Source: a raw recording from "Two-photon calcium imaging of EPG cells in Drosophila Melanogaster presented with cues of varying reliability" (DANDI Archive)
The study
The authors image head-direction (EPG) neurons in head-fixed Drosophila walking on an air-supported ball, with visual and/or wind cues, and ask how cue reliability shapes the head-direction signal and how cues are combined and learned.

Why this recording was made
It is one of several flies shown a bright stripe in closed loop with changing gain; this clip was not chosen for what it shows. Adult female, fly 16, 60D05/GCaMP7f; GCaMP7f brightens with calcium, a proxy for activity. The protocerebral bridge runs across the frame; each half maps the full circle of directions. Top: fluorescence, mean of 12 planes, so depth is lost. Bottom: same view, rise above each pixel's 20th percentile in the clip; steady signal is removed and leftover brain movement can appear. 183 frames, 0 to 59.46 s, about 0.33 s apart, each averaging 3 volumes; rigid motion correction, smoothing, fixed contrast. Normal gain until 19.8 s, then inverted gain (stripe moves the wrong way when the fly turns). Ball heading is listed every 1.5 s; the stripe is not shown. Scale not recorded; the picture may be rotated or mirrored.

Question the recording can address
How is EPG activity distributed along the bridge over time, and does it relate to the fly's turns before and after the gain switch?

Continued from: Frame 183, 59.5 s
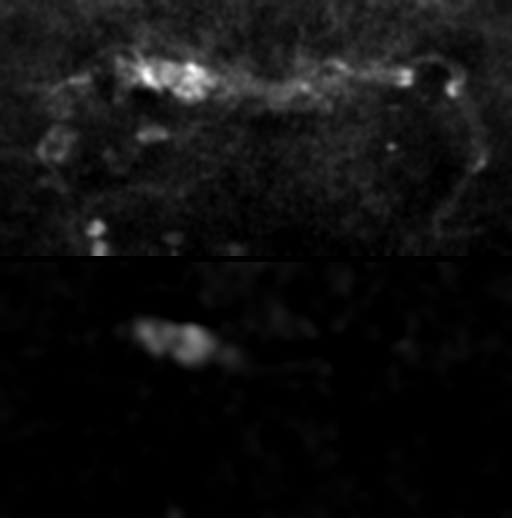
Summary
EPG neurons hold heading as one bump of activity, kept alive by recurrent excitation and broad inhibition. PEN turning signals move it and visual inputs anchor it (known from other work). The bump appears once in each bridge half, and where both copies were visible they moved together.

Under normal gain, the bump lay across the midline wrap point and followed the fly. Positive turns moved it backward (1.6 s) and negative turns moved it forward (3.3, 10.8, 17.0 s). It alternated between broad, weaker states (8.5 s) and strong, narrow advances (5.2, 12.7, 17.0 s). It began weakening by 19.6 s, just before the gain inverted, and was diffuse by 20.9 s.

Under inverted gain, the relation reversed. A positive turn of about 139° (21 to 24 s) went with an advance of about 100° by 25.2 s. The bump rocked until 31.0 s and jumped forward briefly at 32.7 s. It slid back early in the next turn, nearly vanished at 36.6 s and returned farther along at 37.9 s. It went back by 40.2 s and forward by 42.5 s, each time the way the inverted stripe should pull it. Later collapses, at 49.7–52.6 s and 58.5 s, came while heading was nearly constant and ended with the same glomeruli active again (53.6, 59.5 s).

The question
EPG activity forms one wrapped bump rather than several competing headings: paired shifts at 1.6, 5.2, 24.2 and 40.2 s show this best. It occupies the midline and lateral-tip glomeruli before the switch, then mostly the mid-half ones after 24.2 s. From 44.1 s the second copy is mostly too weak to check the pairing.

The bump does relate to turns, and the sign changes with gain. Before the switch it moved about 0.8° for each degree of turning in one direction (correlation -0.93, with a lag of about 0.3 s). Afterwards it moved about 0.7° per degree in the other direction (correlation about +0.75, lag about 0.65 s). The simplest reading is that the stripe overruled self-motion. Much of this rests on the large turn at 21 to 24 s; after 24 s alone the correlation is only 0.4–0.5, and some moves (30.1, 34.6 s) went the self-motion way. The stripe is not shown, and heading every 1.5 s misses quick turns. Among sister recordings, one fly also reversed clearly, while two were mixed.

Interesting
1. The bump may have been updated by the body first and corrected by vision afterwards. During the 84° turn at 33.0 to 34.5 s it moved against the stripe, collapsed, then reappeared about 90° further on, where the stripe should be. At 40.2 s most of the slide came after the turn. This is mainly one event, so confidence is moderate to low. Repeat inverted turns with stripe position and ball speed recorded at full rate, and silence PEN neurons.

2. The bump nearly disappeared when the fly stopped turning (36.6, 49.7–52.6, 58.5 s), and returned in place when heading had not changed. After the switch its peak averaged about a third lower in low-turning intervals, but not before it, and other work finds that EPG amplitude rises with turning speed (PMC5440168). A still stripe or hidden firing could each preserve the heading. Repeat in darkness, with walking recorded and EPG voltage measured.

3. The bump was broader when it was weaker, most clearly before the switch, perhaps because falling EPG output relaxes inhibition. Other work found that amplitude but not width varied with turning speed (PMC5440168), so confidence is moderate. Measure width against amplitude, then partly silence the Δ7 neurons, which are thought to shape the bump.

4. The round spots stay high while activity lies near the midline and lateral tip, fall between 22 and 31 s as the bump leaves, and rise slightly near 35 s when activity returns toward that tip. They may be EPG cell bodies tuned to those headings, with slower calcium. Their fall is too abrupt for simple bleaching, but they follow several glomeruli about equally well, so confidence is low. Trace their neurites alongside a calcium-insensitive marker.

